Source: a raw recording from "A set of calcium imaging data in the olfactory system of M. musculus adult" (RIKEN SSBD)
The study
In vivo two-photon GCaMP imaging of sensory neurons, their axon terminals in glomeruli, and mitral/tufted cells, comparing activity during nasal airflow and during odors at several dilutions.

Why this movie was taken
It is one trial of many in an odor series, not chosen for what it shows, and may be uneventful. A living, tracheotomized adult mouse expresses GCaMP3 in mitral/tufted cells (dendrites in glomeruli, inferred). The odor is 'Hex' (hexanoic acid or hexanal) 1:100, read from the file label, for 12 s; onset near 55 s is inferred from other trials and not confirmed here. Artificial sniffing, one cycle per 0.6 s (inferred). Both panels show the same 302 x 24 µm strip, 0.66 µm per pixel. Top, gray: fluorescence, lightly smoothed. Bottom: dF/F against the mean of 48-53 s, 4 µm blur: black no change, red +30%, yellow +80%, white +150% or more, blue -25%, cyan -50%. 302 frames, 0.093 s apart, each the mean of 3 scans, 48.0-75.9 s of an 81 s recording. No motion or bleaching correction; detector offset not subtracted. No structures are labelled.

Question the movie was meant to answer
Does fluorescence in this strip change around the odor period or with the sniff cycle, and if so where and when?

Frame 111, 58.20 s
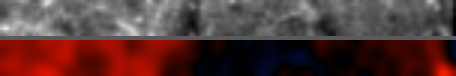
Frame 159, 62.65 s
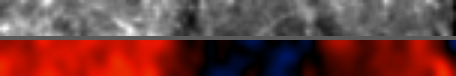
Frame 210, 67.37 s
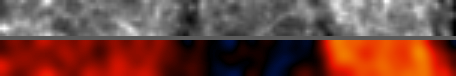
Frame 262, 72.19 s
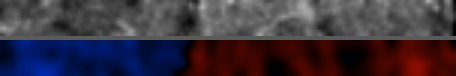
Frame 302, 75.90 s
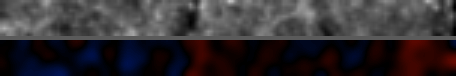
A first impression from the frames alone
Mitral/tufted dendrites of one glomerulus-sized domain respond most strongly when odor ends. GCaMP3 in this domain is already 32-51% above the pre-odor mean. It then jumps from about 34% to about 80% within roughly half a second at 67.84-68.3 s, stays high for about 1.5 s, halves near 69.8 s and is near 10% by 71.2 s. The surge comes about 12 s after the first odor response, which matches the stated exposure, so it is probably an off-response stacked on a late on-response. Release from inhibition, recovery of suppressed sensory terminals, or a concentration change as odor clears (relief of receptor block or of depolarization block in sensory neurons) could each cause it. The last option would give a brief peak as concentration passes through an optimum, and it fits the short plateau.

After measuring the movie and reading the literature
One glomerulus peaks when odor likely ends
In a mouse smelling an odor for about 12 seconds, one small processing unit of the olfactory bulb responded weakly at first, grew slowly, and then gave its largest response at about the time the odor should have ended, in all four trials we could check.

First, what is missing. No valve or concentration trace, blank, changed duration or changed dose could be examined, so odor offset as the cause, and any mechanism, remain inferences.

The observation itself holds in 4 of 4 trials. A domain about 60 µm wide, plausibly one glomerulus's mitral/tufted dendrites, gives its largest response about 12 s after the first odor response (delays 11.31, 11.95, 12.05, 11.87 s), at 1.45-1.73 times any earlier value. In the main movie it is about 6% above baseline early on, ramps from 60.3 s to about 42%, then steps to 80% between 67.74 and 68.30 s and stays above half of peak until 69.88 s. The step is abrupt in 3 of 4; trial 12 climbs gradually out of its ramp. Shifts of about 1 µm, slight clipping and sharp spatial limits exclude motion and gain; averaging of 3 scans and the 4 µm blur soften timing and edges but cannot create the event. Trial 15 has a late onset and a late surge, so the event does not follow the recording clock.

Offset is the natural reading because the stated exposure is 12 s and the left, odor-driven domain declines 0.37-0.74 s after the far domain departs from its ramp, in 4 of 4. A response delayed by a fixed 12 s is not excluded.

On mechanism, several measurements cut both ways. The late fall of the left domain, and the still later fall of the edge domain, give no obvious visible source for release from inhibition; but indicator decay and phase lag could delay the left domain's fall, and hidden neighbours may matter. The left domain's sniff response during the surge does not prove that odor is still present, because airflow alone drives about 0.15 per sniff there. A falling dose passing through an optimum would make a brief peak, yet odor arrival produced no such transient in any of 4 trials. The middle zone also rises, near the surge in 3 of 4 but 1.2 s earlier in trial 12, hinting at an effect wider than one domain. An airflow step is unlikely, since the far domain was hardly airflow-modulated before odor, although the edge domain does rise slightly in 3 of 4.

The nearest paper opened, PMC13066794, already reports offset responses in mitral/tufted glomeruli; decrement-sensitive mitral/tufted units (PMC6397952) and OFF juxtaglomerular cells (PMC3578271) are also known. What is left is a particular time course in one domain: weak start, slow ramp, brief maximum near offset. The probable source paper could not be read. I call it a repeatable new case of a known kind, mechanism undecided.

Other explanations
1. Delayed on-response unrelated to offset (about 10%). For: a ramp precedes it in 4 of 4, and trial 12 is continuous with its ramp. Against: 3 of 4 have an abrupt step at 11.87-12.05 s, with the left domain's decline and the middle-zone rise nearby. A changed exposure length is needed and unavailable.
2. Airflow or pressure step at valve switching (about 5%). For: mid-rise falls near the sniff upstroke in 3 of 4 (-97, -78, -87 degrees; trial 14 +5); the edge domain rises slightly in 3 of 4, possibly bleed from its neighbour. Against: before odor the far domain is hardly airflow-modulated (0.006-0.013; left 0.071-0.077), and the left domain does not rise.
3. Motion, focus, gain, bleaching, averaging (<1%). Against: shifts about 1 µm, sharp limits, 4 of 4 repeats.
4. Release from inhibition by the visible left domain (about 10%, within mechanism b). Against: it falls 0.37-0.74 s later, though indicator decay weakens this.
5. Recovery of suppressed sensory terminals (about 15%, within c). Terminals not imaged; cannot tell.

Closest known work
NEAREST: PMC13066794 (opened passages): awake Thy1-GCaMP6f mice, mitral/tufted dendrites in glomeruli, 5 s odors with PID-verified offset. Same: glomerular offset responses, rebound after suppression, and mention of a transition from ON excitation to OFF activation. Differs: mostly exclusive, anticorrelated, long-lasting patterns; fixed doses. Left as new: the combined time course (weak start, seconds-long ramp, brief maximum near offset) in one domain under inferred artificial sniffing.
PMC6397952 (opened passages): mitral/tufted units respond to concentration decrements between sniffs. Differs: spikes, controlled steps, no ramp in passages read.
PMC3578271 (opened passages): juxtaglomerular OFF cells, proved with three durations. Differs: mainly other cells, 2 s pulses; that duration test is missing here.
PMC8578712 (opened passages): glutamate input to mitral/tufted glomeruli adapts, facilitates or is suppressed over repeated artificial inhalations; would account for a ramp; no offset surge in passages read.
PMC3610170 (opened passages): apparent offset responses in awake mice from sniff bursts; unlikely here, where the 1.67 Hz rhythm is steady.
PMC7335155 (opened passages): receptor antagonism in sensory neurons; no offset response in passages read.

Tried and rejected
My own earlier argument that odor was still present during the surge because the left domain kept 60-100% of its sniff response: rejected, since airflow alone gives about 0.15 per sniff against 0.20-0.21 in odor. That the edge domain is unchanged: wrong, it rises slightly in 3 of 4. That the step is over twice any earlier rise: true in 3 of 4, not trial 12. Middle-zone suppression during odor: mean -0.012 to +0.003, not distinguishable from zero. Middle-zone rise as strictly simultaneous: within 0.3 s of the far domain in 3 of 4, but 1.2 s earlier in trial 12. Onset transient: not found in 4 of 4; the same measure finds the offset surge. Correlation of onset with surge (r 0.99, three trials, trial 12 left out): too few to use. Motion and clipping: rejected.

